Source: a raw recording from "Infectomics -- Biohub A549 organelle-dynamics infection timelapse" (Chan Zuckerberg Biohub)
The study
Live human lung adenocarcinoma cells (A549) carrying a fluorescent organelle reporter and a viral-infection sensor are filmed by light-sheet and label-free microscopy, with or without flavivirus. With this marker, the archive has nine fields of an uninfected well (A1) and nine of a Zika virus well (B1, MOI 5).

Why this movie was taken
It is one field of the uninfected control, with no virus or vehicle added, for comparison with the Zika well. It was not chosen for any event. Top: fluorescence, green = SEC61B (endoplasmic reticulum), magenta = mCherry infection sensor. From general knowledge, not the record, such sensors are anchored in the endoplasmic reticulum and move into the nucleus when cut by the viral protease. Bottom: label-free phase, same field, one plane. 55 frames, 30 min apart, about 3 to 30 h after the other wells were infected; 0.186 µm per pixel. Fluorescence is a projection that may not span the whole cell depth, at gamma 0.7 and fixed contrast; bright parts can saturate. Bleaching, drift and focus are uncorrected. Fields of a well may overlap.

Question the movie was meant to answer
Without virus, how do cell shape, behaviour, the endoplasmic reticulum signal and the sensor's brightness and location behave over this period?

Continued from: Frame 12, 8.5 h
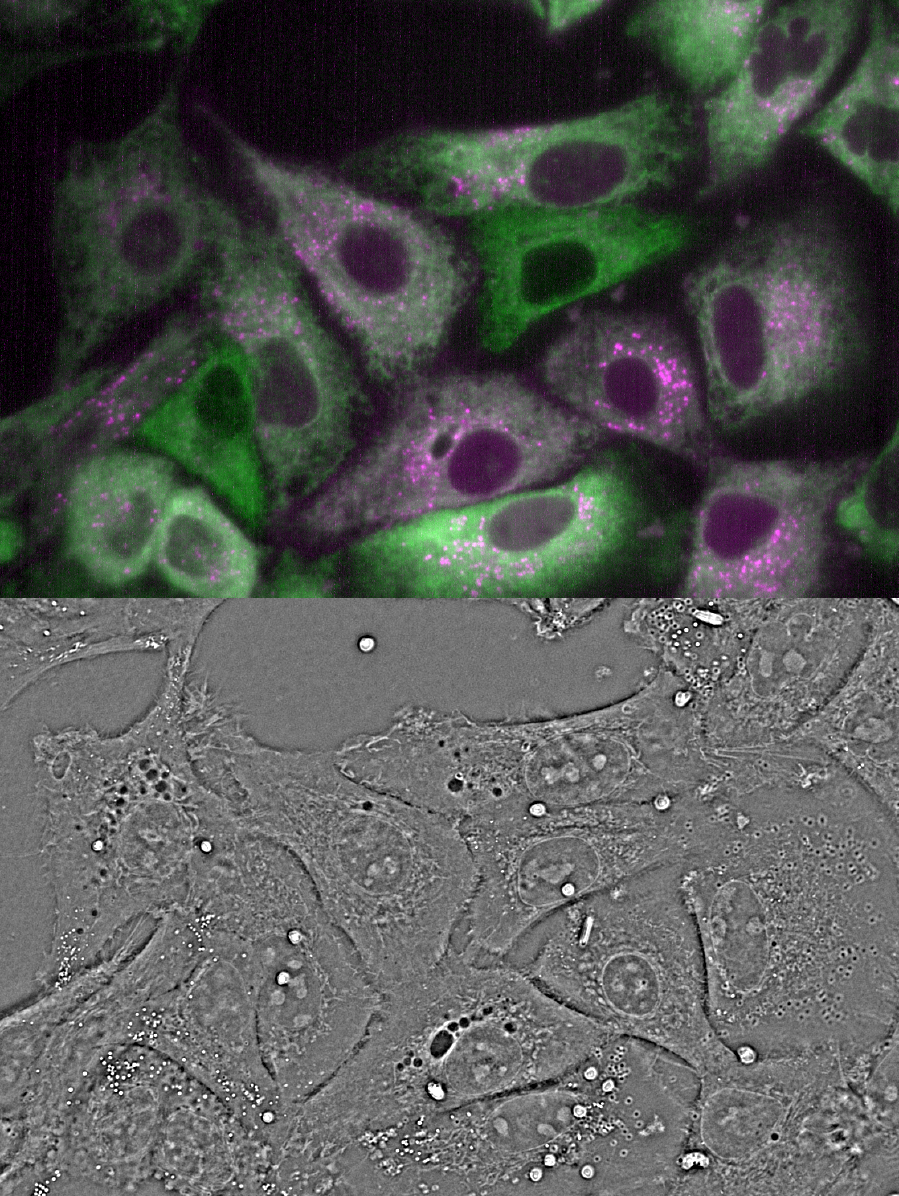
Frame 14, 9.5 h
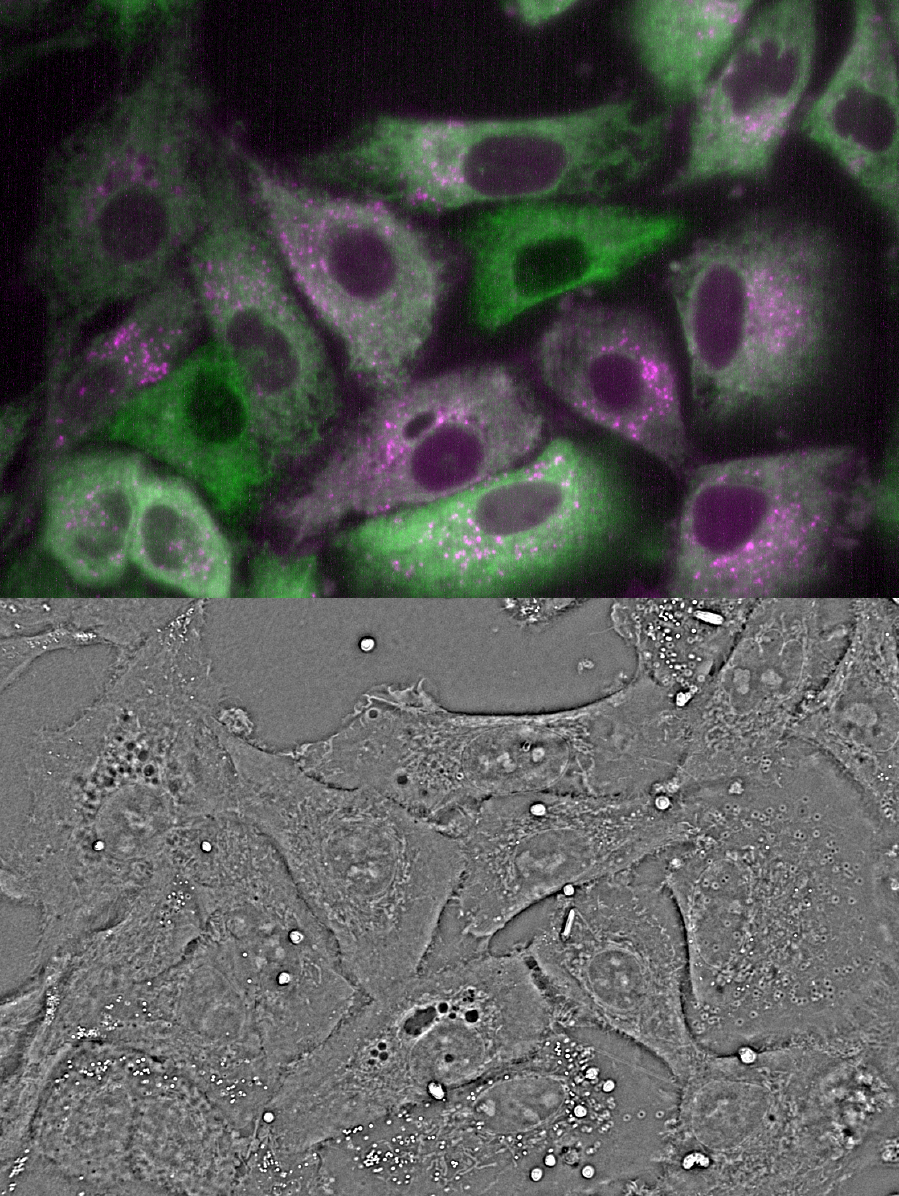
The sheet is closing its gaps. The edge cell has pushed a thin lamella sideways across much of the open space at the margin, with faint SEC61B following, while its vacuoles stay beside the nucleus. The third vacuolated cell has polarised along the free edge: its nucleus advanced about 8 µm beyond the shared shift, toward its ruffled end, now close behind its sensor puncta. Actomyosin or microtubule motors could carry the nucleus this way.

The bright crawling cell flattened into a broad shape and its SEC61B dimmed, as expected when ER spreads thinner, though bleaching or focus may contribute. In the cell pressed between it and the central cell, the nucleus was smooth at 9.0 h but is now notched, with SEC61B filling the notch. This supports reversible deformation, perhaps by squeezing or cytoskeletal pull.

The second vacuolated cell keeps its large vacuole, now longer and reoriented, so this compartment persists for over an hour. No nucleus gains cleavage-like sensor signal.

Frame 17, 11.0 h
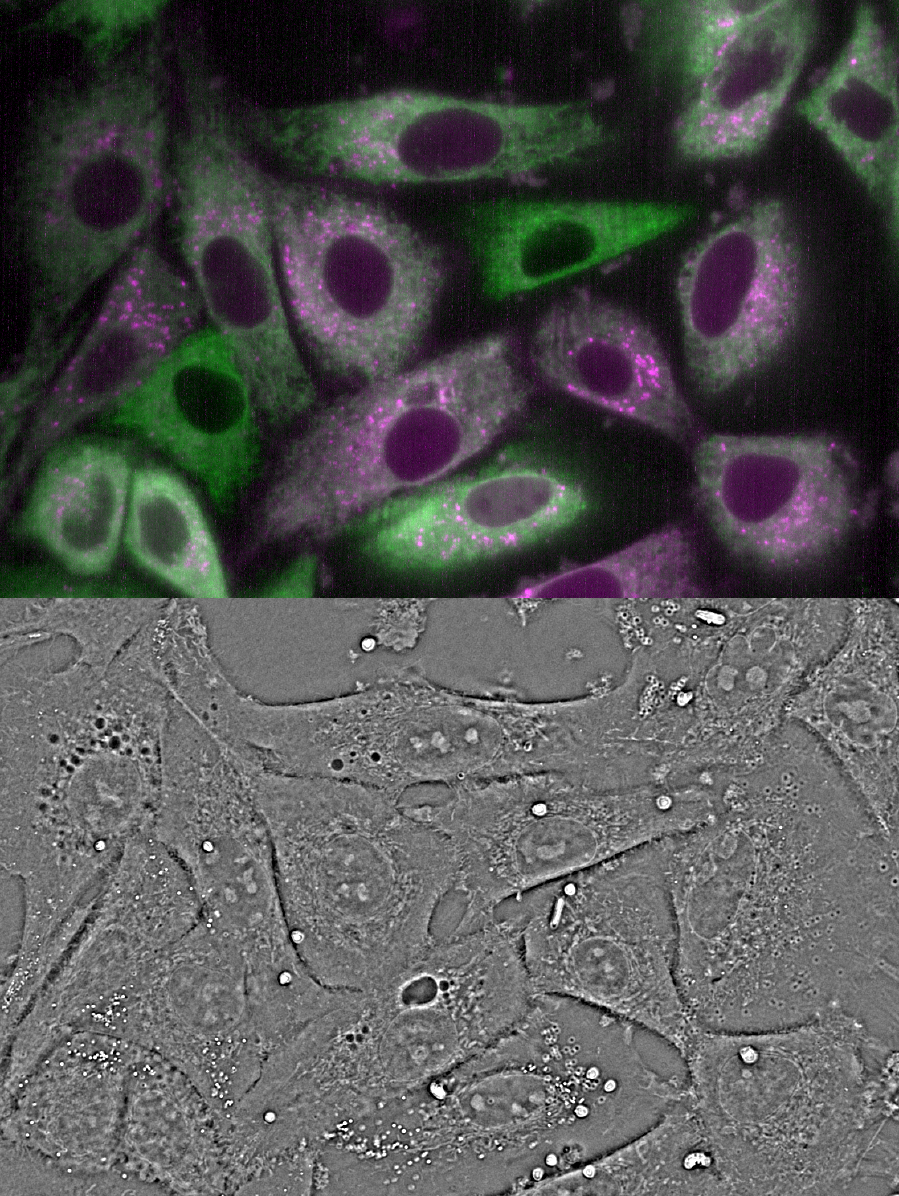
The cell with the notched nucleus is threading itself between the central cell and the edge cell, toward the free margin. By 10.0 h its nucleus had smoothed. It has advanced about 9 µm since 9.5 h and lengthened into a narrow oval, while SEC61B-marked ER ran ahead into a long process. This confirms that the notch was reversible; neighbours probably squeeze the nucleus as actomyosin or microtubule motors move it.

The third vacuolated cell keeps polarising: its ruffle has subsided into a smooth concave margin, and its nucleus moved another 10 µm or so the same way. The edge cell's vacuoles have spread out around its nucleus. The second cell's large vacuole rounded up, and its SEC61B-poor hole became less distinct, perhaps because it changed height. The daughters now show a dark seam between their ER.

A sensor-rich cell enters from the lower border with a tinted nucleus. Elsewhere nuclei look more tinted together, but their sensor is flat or slightly lower than at 10.5 h while SEC61B over them falls by about half and ER footprints shrink inside broad phase outlines. A focal shift unmasking sensor already there fits; cleavage does not.

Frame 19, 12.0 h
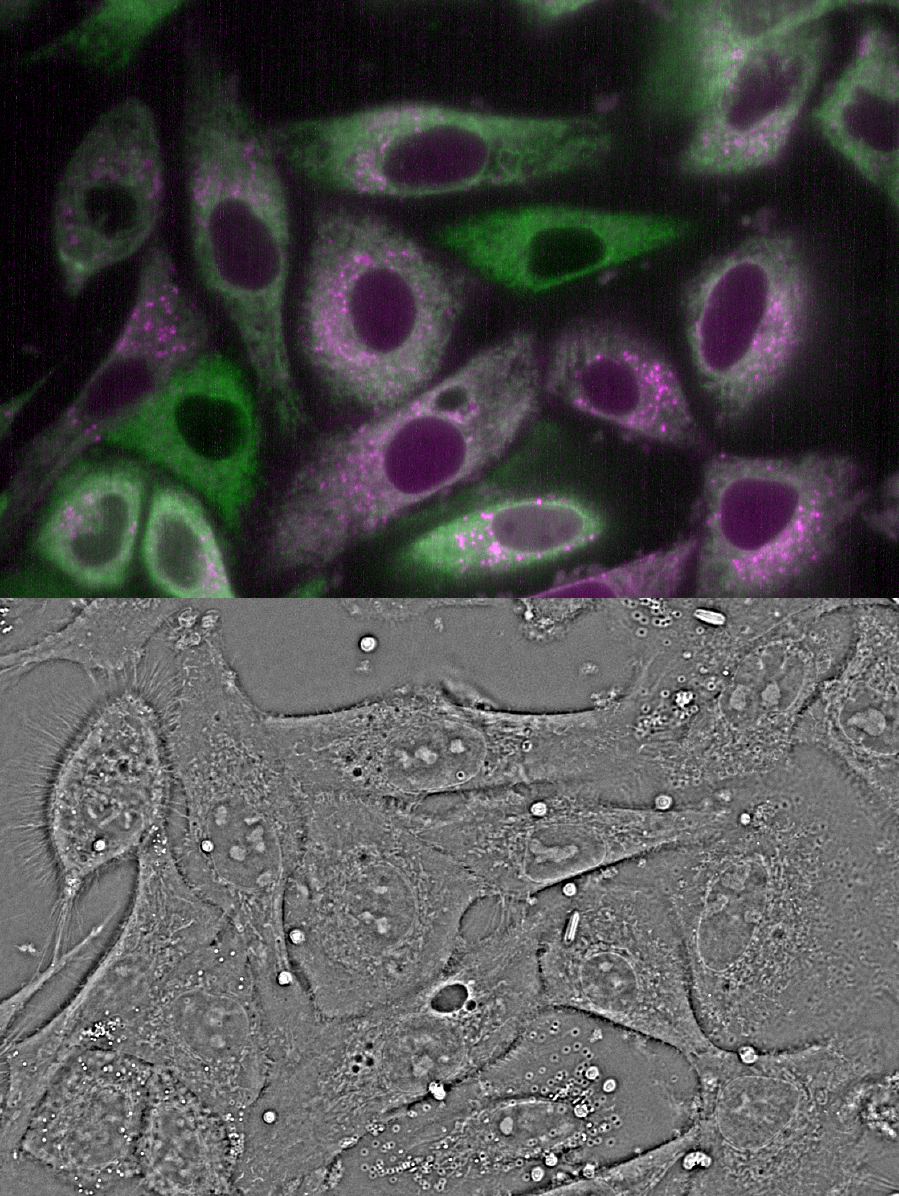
The vacuolated edge cell is rounding up, probably to enter mitosis, so its vacuoles did not stop it from leaving interphase. It is still spread at 11.5 h. By 12.0 h it has contracted to an oval about 17 by 28 µm, fringed by retraction fibres and still anchored by a tail. Its outlined nucleus and nucleoli have given way to short rods in phase, plausibly condensing chromosomes. SEC61B surrounds a smaller, less regular gap that has lost its sensor tint, which would fit envelope breakdown mixing nuclear and cytoplasmic contents, though focus could also explain it. Few dark vacuoles remain visible; thickening may hide them. Division would confirm mitosis over early death.

Its retraction reopens substrate at the margin. Relative to its neighbours' nuclei, the threading cell's nucleus advanced another 8 µm or so.

The second cell's large vacuole shows again as a sharp SEC61B-poor hole, supporting a change of height at 11.0 h rather than loss. No interphase nucleus gains cleavage-like sensor signal.

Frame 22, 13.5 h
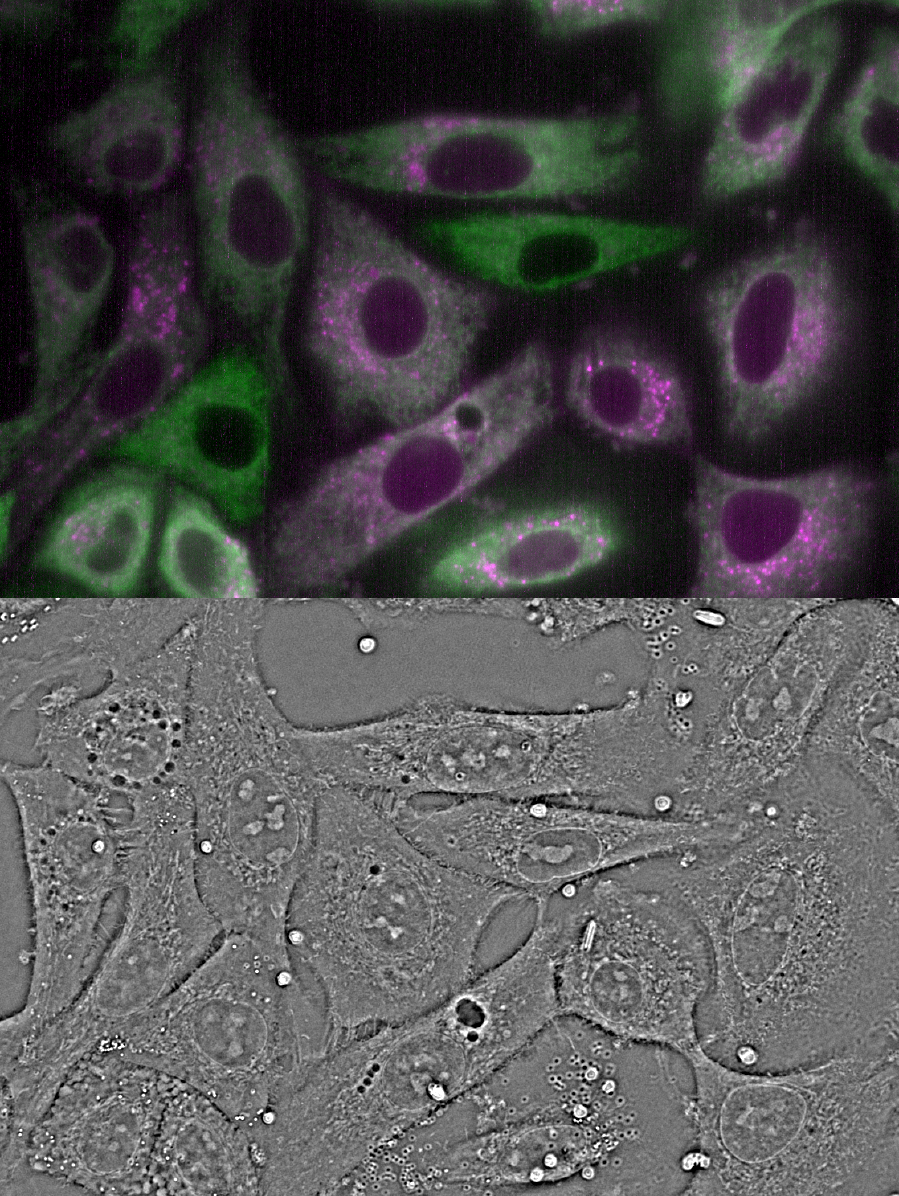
The edge cell has completed mitosis, settling the doubt about early death. By 12.5 h it was two round daughters; by 13.0 h both were respreading, and by 13.5 h each is flat with a SEC61B-poor nucleus, as expected once ER closes into a nuclear envelope. Unlike the earlier pair, they are spreading apart: the lower one runs along the reopened margin, with fine threads still between them.

Both carry dark vacuoles, ringing the upper nucleus and lining the lower cell's side. Some were probably inherited and hidden by rounding, although renewed uptake could add to them. Neither new nucleus stands out for sensor, so mixing during division left no lasting cleavage-like signal.

The second vacuolated cell's large vacuole has become rounder, at about 4 µm. The small sensor-rich cell narrowed by 13.0 h, then spread a broad lamella within 30 min, while its puncta stayed perinuclear. The grey nucleus near the lower border shows SEC61B as well as sensor, but the two have not kept pace: since 3.0 h SEC61B over it has fallen by about half, its sensor by only about an eighth. Out-of-focus ER therefore explains part of that nuclear signal, and a steady free mCherry pool may supply the rest.

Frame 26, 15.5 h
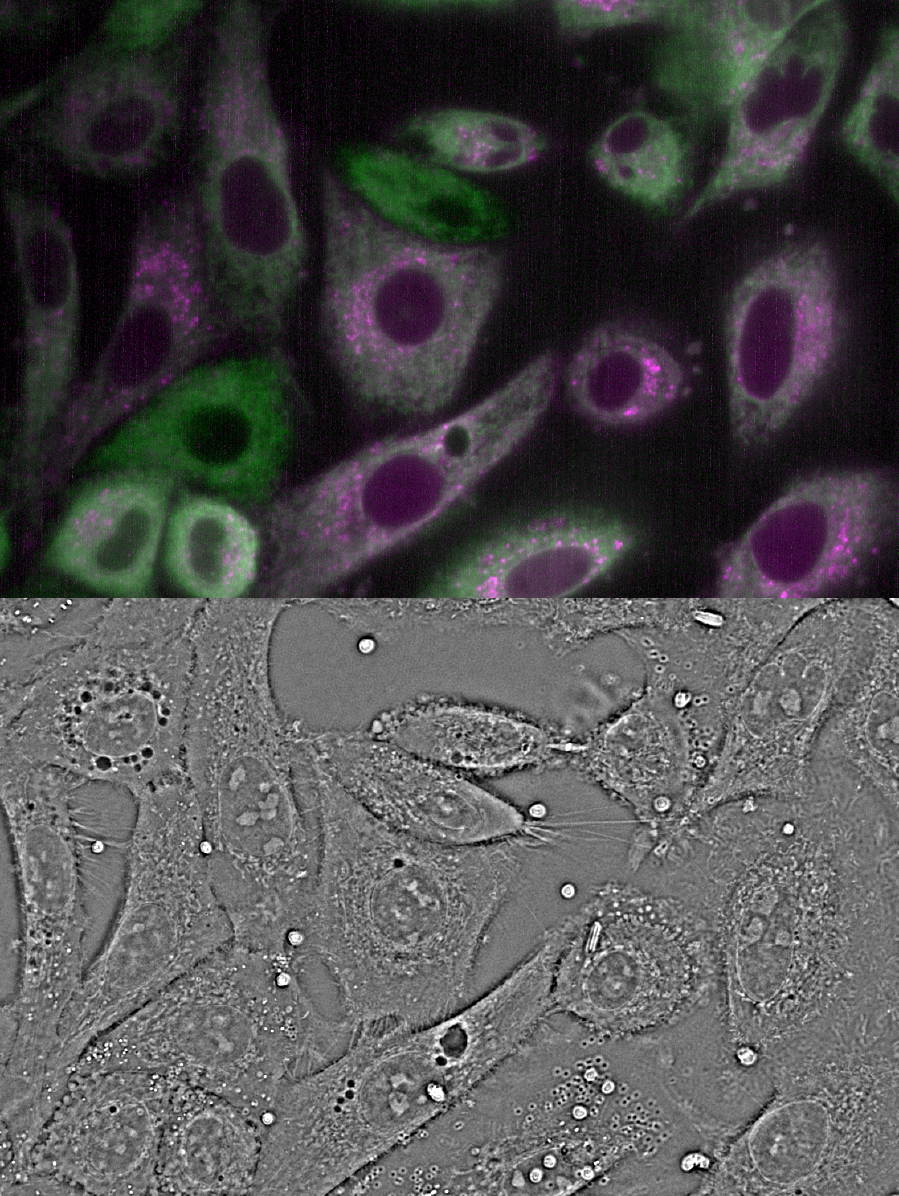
A third cell has divided: the elongated one along the upper free margin, apparently the third vacuolated cell. At 14.0 h it is still spread, with its sensor puncta gathered into one clump beside the nucleus. It is rounded with retraction fibres at 14.5 h, and split in two by 15.0 h. The daughters are now respreading, joined by a thin bright link that is probably a midbody bridge. The left one holds more puncta, so these bodies are shared unevenly. SEC61B-poor gaps have returned in both but look divided, perhaps by nuclear lobes, ER folds or a vacuole. Neither shows cleavage-like nuclear sensor.

The bright SEC61B-rich spindle below pulled in its tail, leaving long retraction fibres, and its nucleus moved roughly 18 µm the other way, mostly after 14.5 h. The lower-border cell released its process beside the small sensor-rich cell by 15.0 h. Rounding and detachment are reopening gaps, so the closure noted at 9.5 h was local and temporary. The second cell's large vacuole persists.

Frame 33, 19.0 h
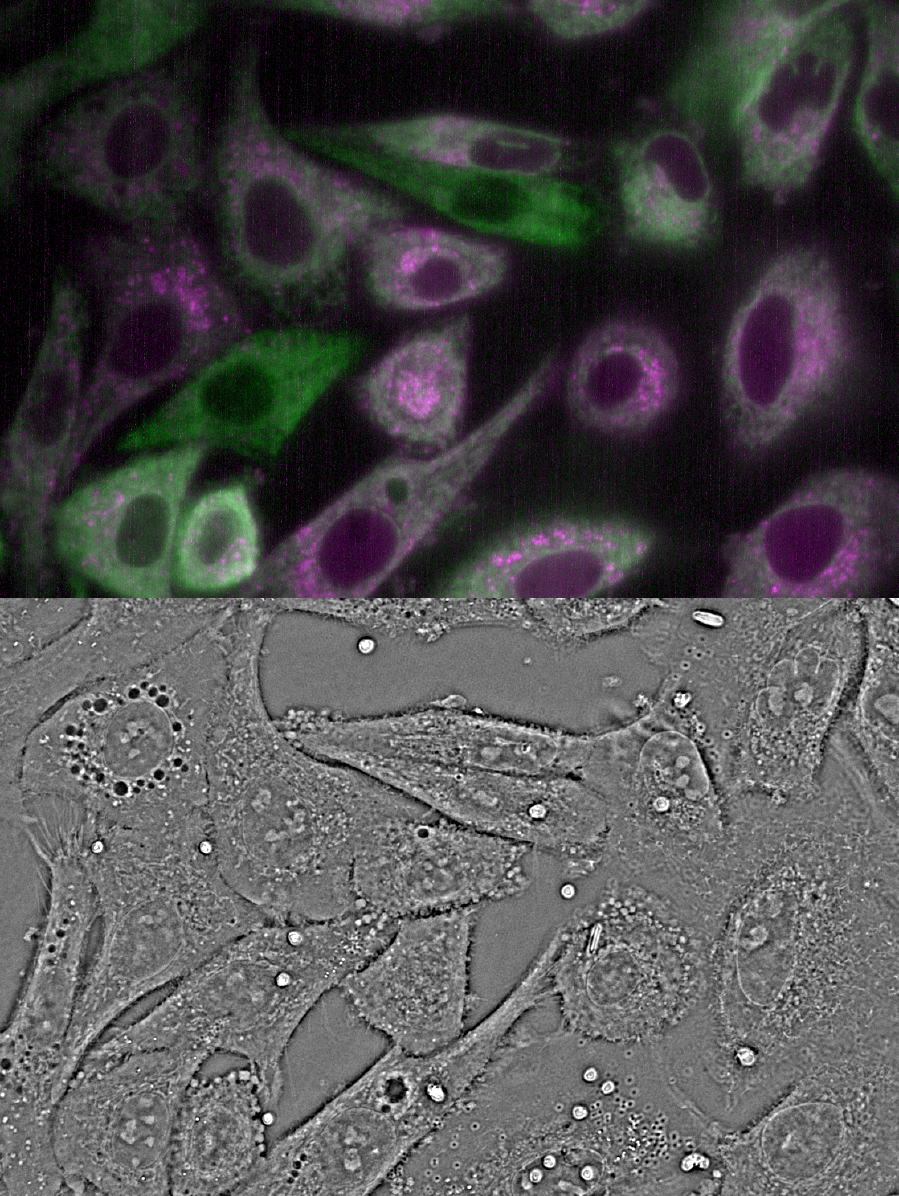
A fourth cell has divided: the central one. At 16.0 h it is still flat, but patchy signal already crosses its nucleus, perhaps from early envelope reorganisation. It is round by 16.5 h, with SEC61B ringing a small gap, and two daughters by 17.0 h. Both now respread and carry sensor puncta. The upper has a clear SEC61B-poor nucleus, while puncta cluster over the centre of the more compact lower daughter. Their graininess and accompanying SEC61B favour perinuclear bodies overlying the nucleus, not freed mCherry, but a threshold could miscall it.

Neighbours take up the vacated space: the bright crawling cell narrows into a spindle by 18.0 h, then broadens into the gap. The second vacuolated cell's nucleus and large vacuole travel over 10 µm together, away from a thinning tail.

In the left upper-margin daughter, an SEC61B line along the nucleus favours an envelope fold over the vacuole considered at 15.5 h. The upper edge-cell daughter's perinuclear vacuoles persist and look larger.

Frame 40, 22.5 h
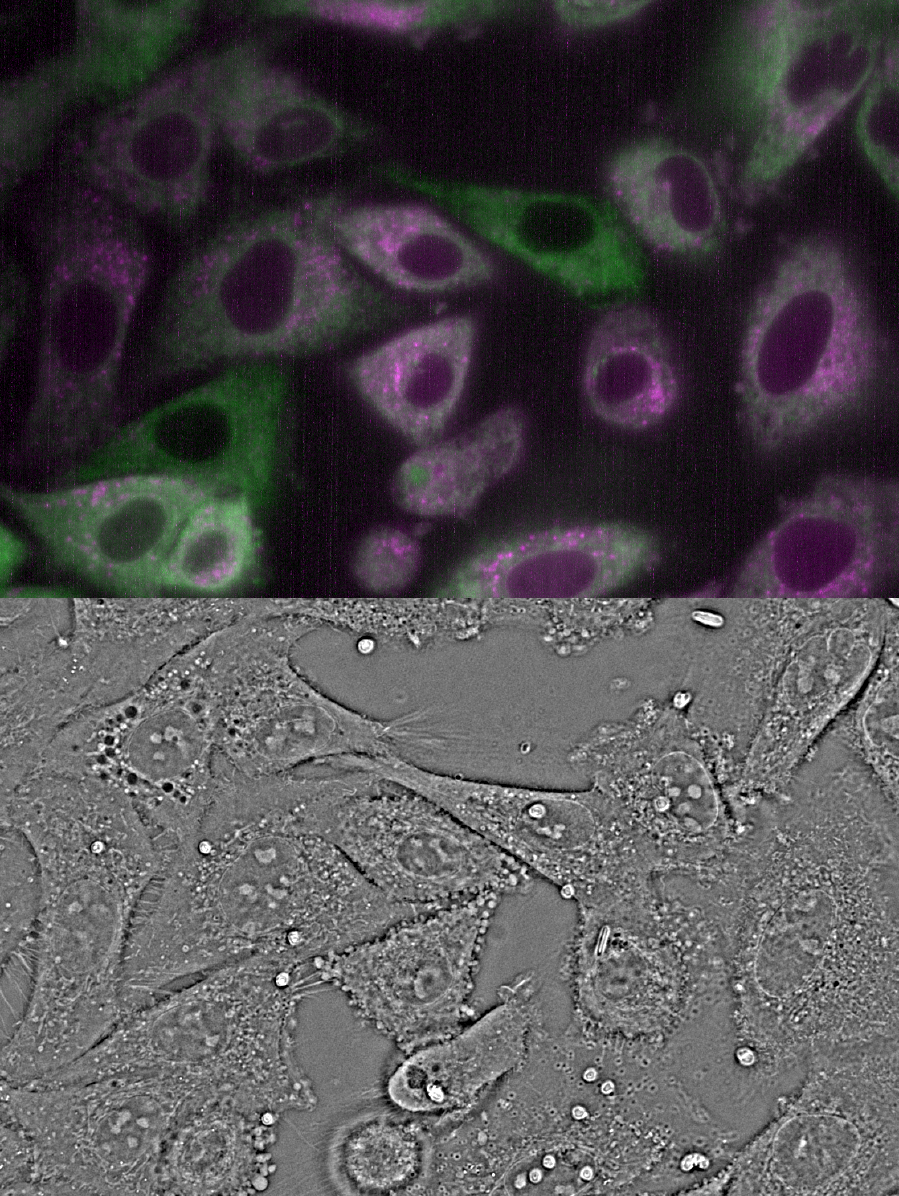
The second vacuolated cell has rounded up and apparently divided, making it the fifth division. It is shortening by 21.5 h, and by 22.0 h it is a ball with a tail and an irregular central gap ringed by sensor puncta. At 22.5 h two bodies remain: a small sphere and an elongated one holding the large vacuole. That vacuole was therefore not split, but passed to one side. Neither body shows a clear nucleus yet, so fragmentation remains possible until they respread. The vacuole now shows green-channel signal with little sensor, so my "SEC61B-poor hole" no longer fits; overlying ER, internalised reporter or autofluorescence could explain it.

In the central cell's lower daughter, a clear nucleus emerges by 21.0 h with puncta beside it, confirming that they had overlain it rather than released mCherry.

The upper-margin daughter with the folded envelope reversed, its nucleus travelling over 30 µm to the vacuolated edge-cell daughter and leaving retraction fibres. Its bright neighbour moved oppositely and took over the margin.

